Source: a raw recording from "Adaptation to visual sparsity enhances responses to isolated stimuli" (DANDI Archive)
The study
The authors image genetically targeted neurons of the motion-vision pathways in the optic lobe of living, head-fixed Drosophila viewing light and dark patterns, and ask whether and how these cells adapt to stimulus sparsity, that is, whether contrast changes are rare and isolated or dense. The optic lobe is built of repeating columns; neighbouring columns serve neighbouring points of the visual field.

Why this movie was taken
It is one of many recordings covering several cell types, here L3 lamina neurons, postsynaptic to photoreceptors, in a female 2-7 days old (listed genotype +;UASGC6f_+;0595_+). GCaMP6f is brighter when calcium rises. One optical plane; first minute of a 15 min recording. Top: fluorescence. Bottom: difference from each pixel's median in this clip (grey none, white brighter, black dimmer). Four raw frames are averaged per frame, about 0.31 s each at the stated 13 frames/s (the file also lists 3, so timing is somewhat uncertain). Background subtracted, smoothed, fixed contrast. Stimulus identity and times, scale and orientation are not recorded. Speckle is photon noise; paired black and white edges may be tissue motion; faint stripes may be stray stimulus light. Bleaching was not corrected.

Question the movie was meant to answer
Does L3 calcium change while the fly views visual stimuli, and where and when in the imaged plane?

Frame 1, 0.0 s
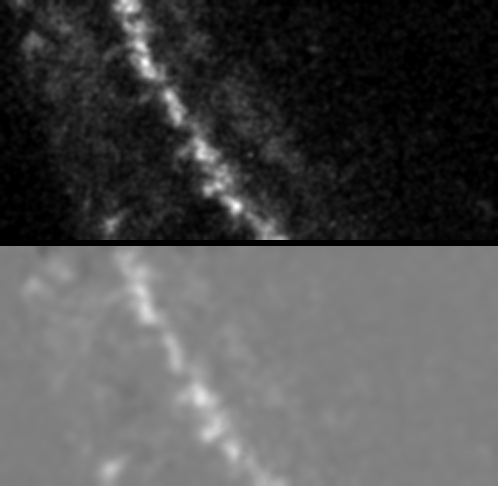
L3 neurons, one per column, carry photoreceptor output from the lamina into the medulla, where in published anatomy their axons end in layer M3. The beaded band is therefore probably a row of L3 terminals cut across many columns, each swelling roughly one terminal or part of one, so position along it would map to position in visual space. The fainter haze flanking it may be axons, out-of-focus arbors or weak off-target expression.

In other work, photoreceptors release histamine in light, which opens chloride channels and inhibits L3. Dimming lifts that inhibition, L3 depolarizes without needing spikes, and calcium enters the terminals to drive transmitter release. L3 responses are unusually sustained, so they report luminance as well as contrast decrements. The recording asks whether terminal calcium follows the patterns, and whether columns act together or in turn.

At this moment terminal calcium appears high: GCaMP6f exceeds its clip median along nearly the whole band, and in a separate small process beside it, with little paired dark edging to suggest movement. Such shared elevation would fit a dark or recently dimmed field, but the stimulus is unknown. Later bleaching or a focus change could also make the first frame look bright, so a fall and recovery would be more telling.

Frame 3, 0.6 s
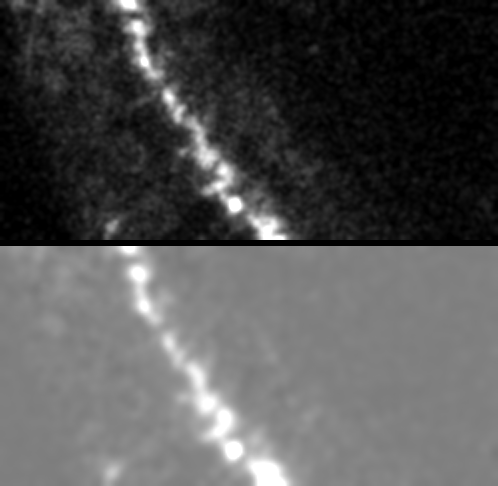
The L3 terminals gain calcium together over about half a second, but by unequal amounts. GCaMP6f in the end cluster more than doubles by 0.6 s. The compact swelling rises by nearly half, almost all of it by 0.3 s, and the middle terminals on the cluster's side gain about 40%. The opposite half gains only some 10-30%. Bleaching cannot produce such a rise.

A shared darkening would explain it: less histamine reaches L3, the cells stay depolarized, and calcium channels keep admitting calcium. GCaMP6f typically rises within roughly a tenth of a second, so the cluster's longer climb suggests continuing input rather than sensor lag alone. Stray light in unlabelled tissue stays weak throughout, which fits a dark display. The uneven gain could mean that columns see different luminance, or simply that terminals differ in expression or in how the plane cuts them.

The small separate process starts high and hardly changes, and the flanking haze shows no consistent loss. A whole-plane focus shift is therefore a poor explanation for the terminals' gain, although the beads do look sharper.

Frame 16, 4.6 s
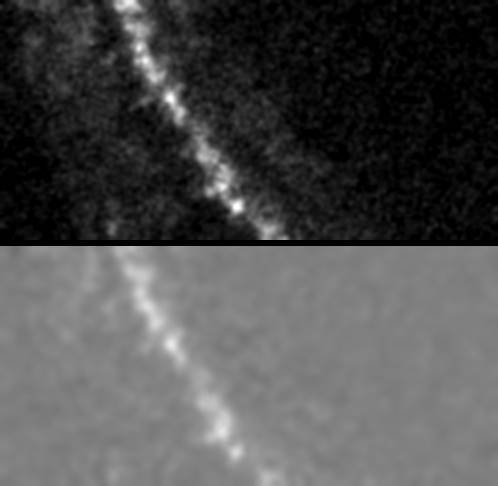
The L3 terminals lose calcium slowly while the display stays dim, then split when light returns. From 0.9 to 4.0 s GCaMP6f falls along the whole row, in the end cluster from about 3.1 to 2.4 times its clip median, yet stays well above it. Stray light in unlabelled tissue remains weak and declines slightly, so brighter light is not the cause. L3 is probably adapting partly to steady darkness: input weakens, channels admit less, and pumps and exchangers clear the rest. Early bleaching could add to this.

From 4.0 to 4.3 s stray light jumps, as if the display had lit up. The end cluster and the small separate process lose calcium within about 0.6 s, as expected when histamine inhibits L3. At the same moment the short run of terminals near the middle gains nearly half, and neighbours in the opposite half gain less. That opposite sign is unexpected for L3. Those columns may lie outside the lit area and be disinhibited by their neighbours, or another cell type may be labelled. The beads hold their places, so movement explains the split poorly.

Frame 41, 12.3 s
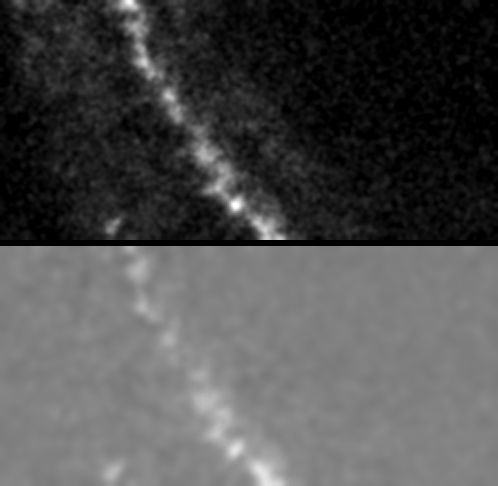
The L3 terminals on the cluster's side now pulse with a regular cycle of about 2 s. GCaMP6f in the end cluster peaks near 5.5, 7.4, 9.5 and 11.7 s and falls to half or less by 6.8, 8.9 and 11.1 s. The compact swelling, the middle terminals beyond it and the small separate process follow. Stray light in unlabelled tissue keeps the same cycle in reverse: calcium rises as it dims and falls as it brightens.

That is the sign expected of L3. Dimming cuts histamine release, L3 depolarizes and calcium enters; returning light restores inhibition. In another fly of this dataset, ON-pathway Tm3 cells pulse at the bright phases of the same cycle, so a flashing display is the likely driver. The neurites beside the row on the separate process's side also brighten at each dimming, but decay sooner than the cluster.

The short run near the middle pulses in opposition, peaking near 6.5, 8.6 and 10.8 s with the light, while the outermost opposite terminals mainly decline. Surround effects or another labelled cell type could explain the inversion. Beads occupy the same places at peaks and troughs, so rocking of the tissue is not needed.

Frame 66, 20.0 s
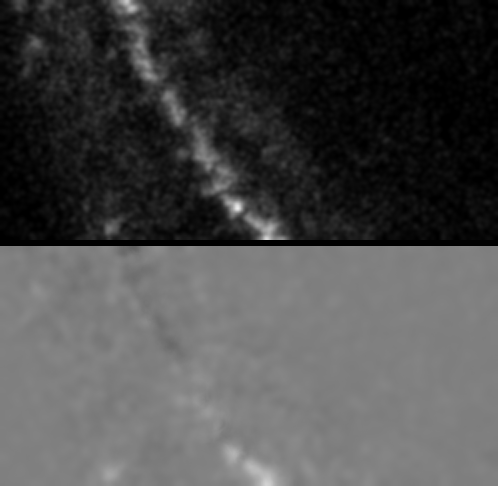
The L3 terminals on the cluster's side complete three more pulses, then hold a steady, moderate elevation. GCaMP6f in the end cluster peaks at 13.5, 15.7 and 17.8 s, each time as stray light dims, with troughs near 13, 15 and 17 s. After 18.2 s stray light stays at its lowest and the pulsing stops, but the cluster remains about 1.5 times its clip median to 20.0 s. Sustained darkness would do this: little histamine reaches L3, and calcium channels keep admitting calcium, as expected of luminance-sensitive cells (PMC8967382).

The pulses are shrinking. The cluster's swing is roughly a third smaller than in the first cycles, because the peaks fall more than the troughs. L3 may be adapting to the repeated flashes, though bleaching could contribute.

The opposite half settles at or just below its median and shows no such pulses, apart from small rises in the short run near the middle during the bright phases. The compact swelling and middle terminals pulse but then fade toward median in the dark, so columns, or the cells labelled in them, differ in how long they sustain a response. Reaching the median means typical signal for this minute, not silence.

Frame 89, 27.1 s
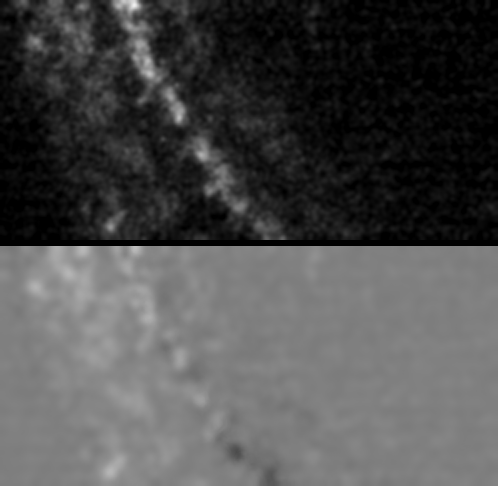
The L3 cluster loses its sustained calcium as the display brightens, and the row then stays low until a new rise starts at the opposite end. GCaMP6f in the end cluster holds near 1.6 times its clip median to 21.2 s, then falls below median by 21.8 s. Stray light in unlabelled tissue steps up at 21.2 s to a lasting middle level. Renewed histamine inhibition under this light would close calcium channels, and pumps clear the remainder. The short run near the middle briefly gains as the cluster falls, again opposite in sign.

From 22.5 to 26.5 s nearly the whole row stays steadily low. The loss follows the light step within about half a second, so neither bleaching nor focus drift is needed to explain it.

At 27.1 s the outer half opposite the cluster exceeds its median, while the compact swelling and end cluster remain low. The neurites on the separate process's side brighten broadly at the same moment, as does the separate process. These neurites also brightened at each dimming during the flashes, so calcium entry is more likely than tissue movement. A local darkening that reaches the opposite end's columns first would explain the start.

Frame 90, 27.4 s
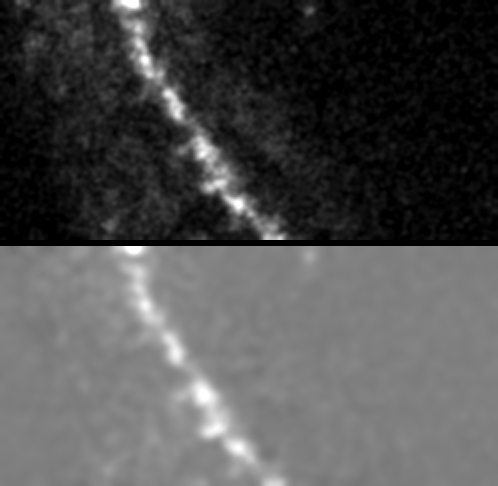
Nearly the whole L3 row now gains terminal calcium, the largest shared rise since the opening seconds. Within one 0.3 s frame GCaMP6f goes from mixed to well above its clip median from end to end, including the compact swelling and end cluster, which were below median at 27.1 s. The end cluster, last to start, is raised least. A dark feature passing quickly over many columns would explain it: histamine release falls, L3 depolarizes and calcium enters the terminals. The speed suits GCaMP6f, but no stimulus record confirms the feature.

The haze on the separate process's side drops back near its median just as the terminals brighten, and the separate process has begun to fall. These neurites therefore rise about 0.3 s before most of the row and recover sooner, as they also did at each dimming during the earlier flashes. That favours brief calcium entry in faster or earlier-reached neurites over a plane shift. The beads hold their places, so a real calcium rise is the best reading for the row. Whether it lasts will show if the darkening is brief.

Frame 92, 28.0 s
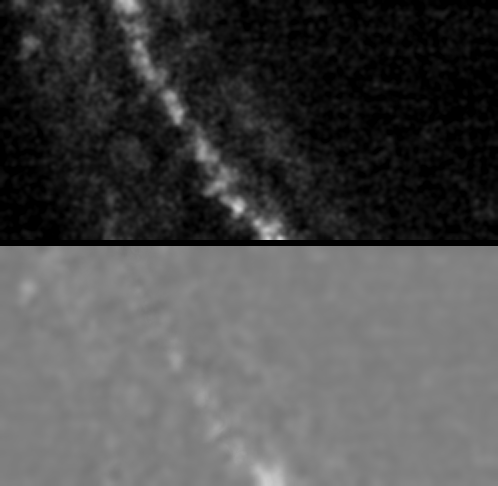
The L3 terminals lose the shared calcium rise within about 0.6 s, in order along the row. GCaMP6f falls first at the end opposite the cluster, which has lost most of its excess by 27.7 s, then in the middle terminals and the compact swelling. The end cluster, only modestly raised at 27.4 s, peaks at 27.7 s and remains the main region above its clip median at 28.0 s.

This fall is about as fast as GCaMP6f can decay once calcium entry stops, so the input was probably brief. L3 usually responds in a sustained way to darkness, so a lasting dimming seems less likely than a dark feature crossing the columns toward the cluster, with returning light restoring histamine inhibition behind it. The response takes only about 0.3 s to travel from one end of the row to the other, near the limit of this frame rate, so its speed is poorly fixed.

The beads hold their places, and the end cluster keeps gaining while the rest fades. The ordered rise and fall therefore support a visual response better than a focus change does, without proving it.

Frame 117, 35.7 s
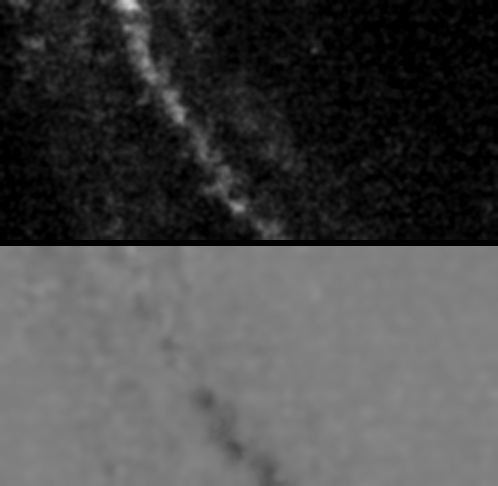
The L3 terminals settle into their longest shared low so far, after one more partial calcium rise. The row is back near its clip median by 28.6 s, which supports a brief rather than lasting input. From 29.2 to 31.1 s GCaMP6f then makes a slower, smaller rise along the whole row, highest near 30 s, including the end cluster, which gains about 40% over its level at 28.9 s. Such a gentle, shared bump would fit a weak or broad dimming, or a rebound after the wave.

By 31.4 s the cluster's half is below median. The loss is deepest from the middle terminals through the compact swelling near 33-34 s. Sustained histamine inhibition under steady light would keep calcium channels closed for several seconds, and stray light indeed holds its middle level. By 35.7 s the end opposite the cluster is back near its median while the other half stays low, so columns may be seeing different luminance.

The end cluster is no lower than it was before the wave, so bleaching has not visibly lowered its floor. The beads largely keep their places, though slight blurring and one-sided dark edging show some movement.

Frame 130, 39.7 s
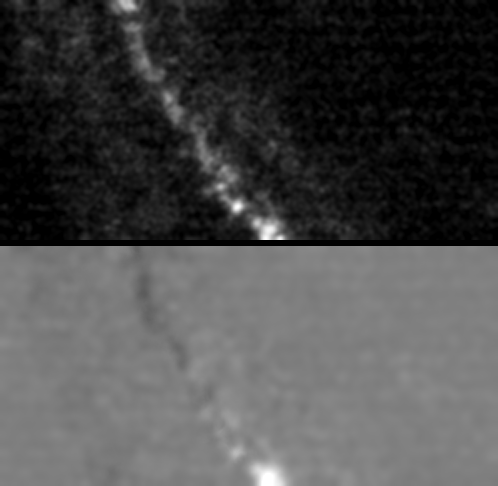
The L3 terminals at the cluster end abruptly regain calcium after a low lasting several seconds. Until 39.1 s, GCaMP6f stays below its clip median from the middle terminals through the end cluster, while the opposite half stays near median, so the low is now regional rather than shared. By 39.7 s the end cluster rises far above median, the compact swelling less so and nearby middle terminals only slightly, while the opposite half dips below.

Local darkening would fit: less histamine reaches the cluster's columns, L3 depolarizes and calcium enters, while columns at the other end probably see brighter light. The size of the rebound shows that bleaching had not caused most of the earlier loss.

The beads keep their places, and the cluster gains far more than the opposite half loses, so a plane tilt alone explains this poorly. Faint stripes now crossing unlabelled tissue may be stray stimulus light, hinting at a display change, but cannot explain so local a rise.

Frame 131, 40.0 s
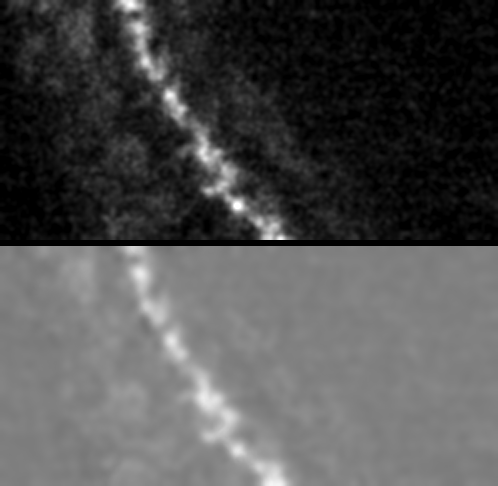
The rise in L3 terminal calcium spreads from the cluster end to the whole row within one 0.3 s frame. GCaMP6f in the opposite half jumps from below its clip median to well above it, and the middle terminals gain strongly, while the end cluster has already passed its peak but stays elevated.

This order would fit a dark edge or bar sweeping across the columns, or dimming that reached the cluster's columns first: histamine release falls column by column, L3 depolarizes and calcium enters. The cluster's early decline suggests its input is already weakening. Here the cluster leads, whereas around 27.4-28.0 s it peaked last, so any travelling feature probably moved the other way.

The compact swelling and other beads hold their places, which favours calcium over a plane shift. However, the beads look sharper, slight dark edging appears, and the flanking haze brightens weakly in patches, so some movement may contribute.

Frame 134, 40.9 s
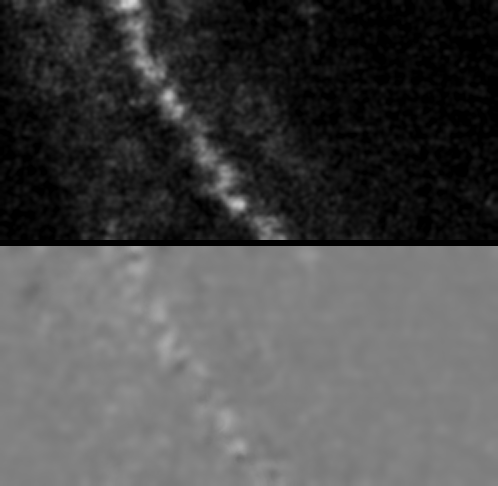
The L3 terminals lose most of the shared calcium rise within about a second, broadly in the order they gained it. By 40.3 s GCaMP6f has fallen in the end cluster and middle terminals, while the outermost opposite terminals are still brightening. That end fades from 40.6 s. By 40.9 s the row lies only about 10-30% above its clip median.

Rise and fall both starting at the cluster would fit a brief dark feature crossing the columns: behind it, returning light restores histamine inhibition, calcium channels close, and pumps clear the calcium. This is the reverse of the order at 27.4-28.0 s, as motion the other way would predict, though two events cannot establish it. Here too the response needs only about 0.3 s to cross the row, so both features move fast.

The cluster's half was well below median before the wave, so its terminals still hold extra calcium at 40.9 s. This slower tail follows the fast fall and could reflect slow clearance or a gradual return of light. Paired dark edges show slight movement, but the remaining excess covers the whole row rather than isolated patches.

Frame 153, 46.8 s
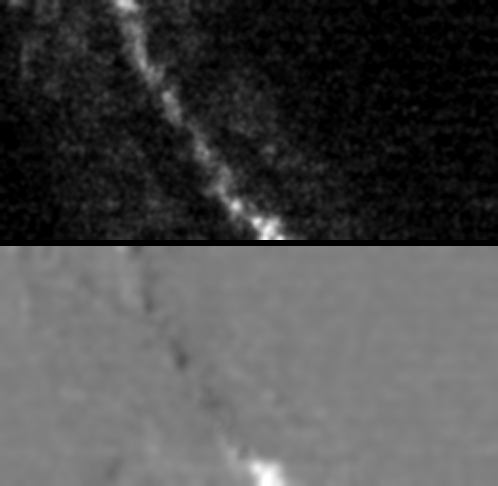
The L3 terminals return to a regional low for several seconds, then the end cluster regains calcium abruptly, much as at 39.7 s. By 41.8 s GCaMP6f is below its clip median from the middle terminals through the cluster, while the outermost opposite terminals stay near or slightly above it. The cluster creeps back toward median by 44.9-45.8 s, then by 46.8 s rises far above it; the compact swelling gains only modestly and most of the row stays slightly low.

Renewed histamine inhibition would explain the low, and local darkening that reaches the cluster's columns first would explain the rebound. Recurrence of this pattern after about 7 s favours a repeated visual feature over chance movement, though the fly's own movement could also recur. If a dark edge is crossing as before, the rest of the row should rise next.

Paired bright and dark edges along the opposite end show a slight sideways shift, so its weak changes say little about calcium, but the cluster's large gain has no matching loss beside it.

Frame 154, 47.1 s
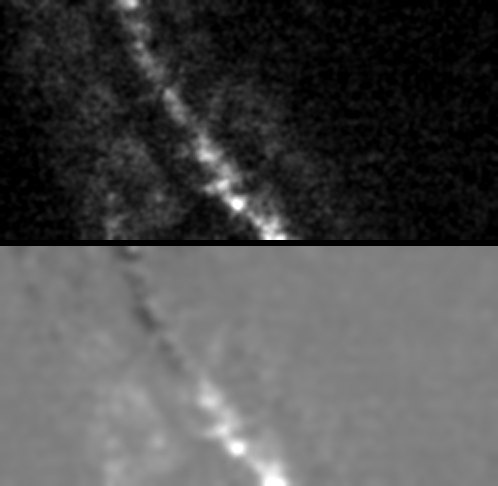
The rise in L3 terminal calcium spreads inward from the end cluster, partly as predicted at 46.8 s. Within one 0.3 s frame, GCaMP6f in the compact swelling and adjoining middle terminals climbs to well above its clip median. The cluster stays high, while the opposite half remains below median or, in the short run near the middle, just at it. A dark edge advancing across the columns would explain this: histamine release falls in successive columns, L3 depolarizes and calcium enters. At 40.0 s the whole row had joined by this stage, so this spread is slower.

The neurites on the separate process's side brighten only beside the terminals that are active now, and the separate process brightens with them. The haze beside the opposite half does not change. A plane shift should not follow the advancing front in this way, so calcium entry into neurites serving the same part of visual space is more likely. At 27.1 s the same kind of haze appeared beside the opposite end, where that wave started. A later rise in the opposite half would strengthen the case for a travelling stimulus.

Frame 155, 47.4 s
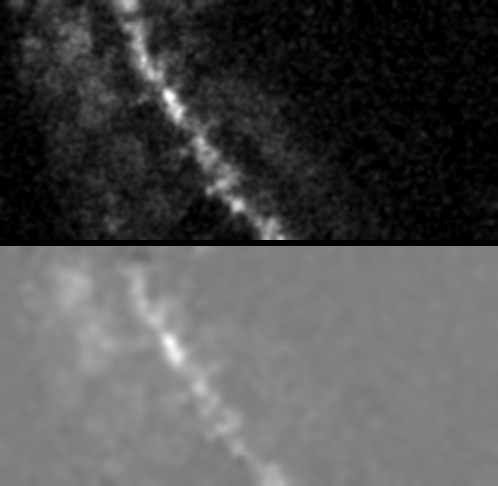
The rise in L3 terminal calcium now reaches the opposite half, as a travelling dark feature predicted. In one 0.3 s frame, GCaMP6f there climbs from near or below its clip median to well above it, most strongly in a short run of terminals toward the middle. The outermost terminals barely join. Meanwhile the end cluster and compact swelling lose most of their excess but stay raised. Histamine release is probably falling in newly darkened columns while returning light restores inhibition, and closes calcium channels, in those darkened first.

The order from cluster to opposite end matches 39.7-40.9 s, strengthening the case for a repeated direction of motion. The feature is slower this time: 0.6 s after it reached the cluster, the outermost terminals have still hardly responded, whereas the earlier wave had filled the row within 0.3 s.

The haze on the separate process's side advances too, fading beside the cluster and brightening beside the opposite half, slightly ahead of the row. Calcium in neurites of the same columns would explain this best. The main beads hold their places, so tilt alone explains the terminal sequence poorly.

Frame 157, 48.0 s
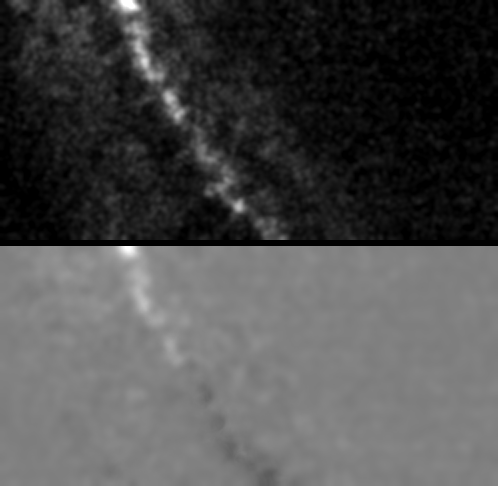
The calcium wave in the L3 row reaches its far end and fades behind. By 47.7 s GCaMP6f in the outermost opposite terminals jumps from slightly above its clip median to far above it, while the short run toward the middle, brightest at 47.4 s, loses most of its excess. By 48.0 s the opposite half is fading too, with its outermost terminals the most strongly raised.

From the end cluster at 46.8 s, the crossing took about 0.9 s, some three times longer than the wave at 40 s. A dark feature passing successive columns would explain it: histamine release falls, L3 depolarizes, then returning light closes calcium channels. Features may be moving at different speeds, or at different angles across the columns cut by this plane. The cluster and compact swelling now dip below median, probably reflecting renewed inhibition.

The haze on the separate process's side peaks beside the outermost terminals at 47.7 s, then fades. It has now advanced with the wave along the whole row, which favours calcium in neurites of the same columns over a change of focus.

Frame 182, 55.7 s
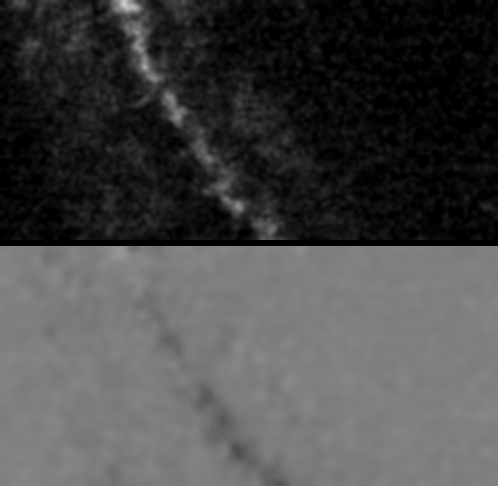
The L3 terminals return to low calcium across the row after the wave, with one small, slow rise on the way and no new wave. GCaMP6f in the compact swelling and end cluster, below median at 48.0 s, climbs back to median by 49.5 s. The short run near the middle and the outermost opposite terminals reach about 20% above theirs, and all fade by 51.4 s. This resembles the gentle bump near 30 s, which also peaked some 2.5 s after a wave, so it may be a rebound in the circuit or a weaker feature of the stimulus.

From 51.4 to 55.7 s the row stays low and nearly flat, with the middle terminals, compact swelling and end cluster furthest below median and the outermost opposite terminals close to it. Steady light would maintain histamine inhibition and keep calcium channels closed. The end cluster's floor is about the same as at 22-27 s, so bleaching explains little of this low.

A strict 7 s repeat would bring the cluster's next rise near 54 s. None occurs, so the waves are not evenly timed. Paired edges at 49.2 s show slight movement.

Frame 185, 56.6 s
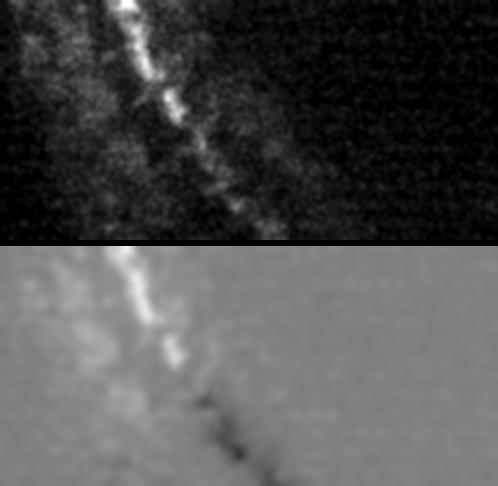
A new calcium rise enters the L3 row from the end opposite the cluster and advances toward the middle. The whole row is below its clip median at 56.0 s; at 56.3 s only the outermost opposite terminals brighten, and by 56.6 s GCaMP6f is far above median through that half to the short run near the middle. Beyond a sharp boundary, the compact swelling and end cluster stay low, the swelling at about half its median.

A dark feature moving in the direction inferred for 27.4-28.0 s would explain this: histamine release falls in successive columns, L3 depolarizes and calcium enters. Columns ahead of it probably remain inhibited by light.

The haze on the separate process's side brightens first beside the outermost terminals, then farther along, slightly ahead of the row. At 47.1-47.7 s it also ran slightly ahead, although that wave travelled the other way. A haze that leads in both directions suggests neurites that respond faster than the terminals, rather than only a sideways offset in visual space. The beads hold their places, so movement alone fits poorly; a rise at the cluster should follow.

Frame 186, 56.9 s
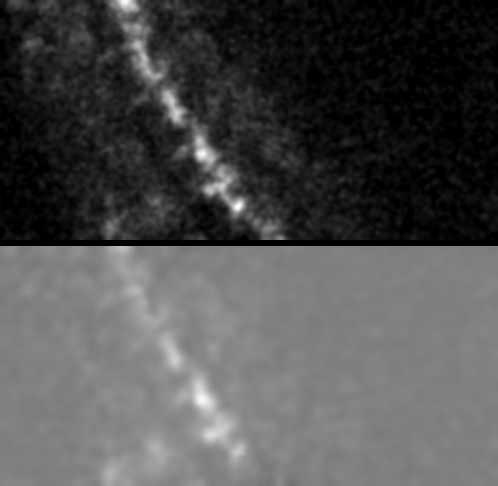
The calcium wave reaches the compact swelling and most of the end cluster, as predicted at 56.6 s. Within one 0.3 s frame, GCaMP6f in these L3 terminals climbs from below its clip median to far above it. The opposite half loses most of its excess, the short run near the middle keeps more, and the outermost terminals beyond the cluster stay near median.

A dark feature crossing toward the cluster would explain this: histamine release falls in newly darkened columns, L3 depolarizes and calcium enters, while returning light probably closes calcium channels behind it. This second wave in the direction seen at 27.4-28.0 s, against two the other way, makes travelling stimuli in both directions more likely.

The beads hold their places. The flanking haze fades beside the opposite half as the small separate process and nearby haze brighten near the cluster end. The separate process also brightened at every dimming during the flashes of the first 18 s, so it probably belongs to cells with the same response sign, here reached slightly before the cluster.

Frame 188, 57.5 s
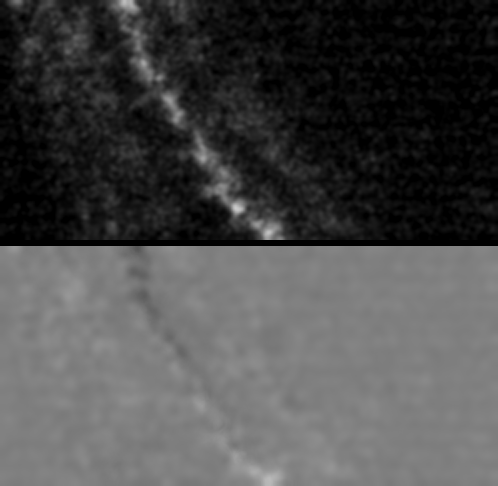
The calcium wave reaches the outermost L3 terminals beyond the cluster and fades behind. At 57.2 s GCaMP6f there jumps from near its clip median to the highest in the row, while the cluster stays high and the compact swelling starts to fall. By 57.5 s only those outermost terminals remain clearly raised, and the opposite half has sunk below median.

A dark feature leaving the imaged columns would explain this: returning light restores histamine inhibition, calcium channels close and pumps clear the terminals. The crossing took about 0.9 s, matching the reverse wave at 46.8-47.7 s, as expected if similar features move both ways at similar speed.

The small separate process and nearby haze fade at 57.2 s, before the neighbouring terminals, so this signal again runs ahead of the row, perhaps because the plane cuts neurites of columns reached earlier. Dark edging along one side at 57.5 s indicates a slight shift, so the depth of the opposite half's dip is uncertain.

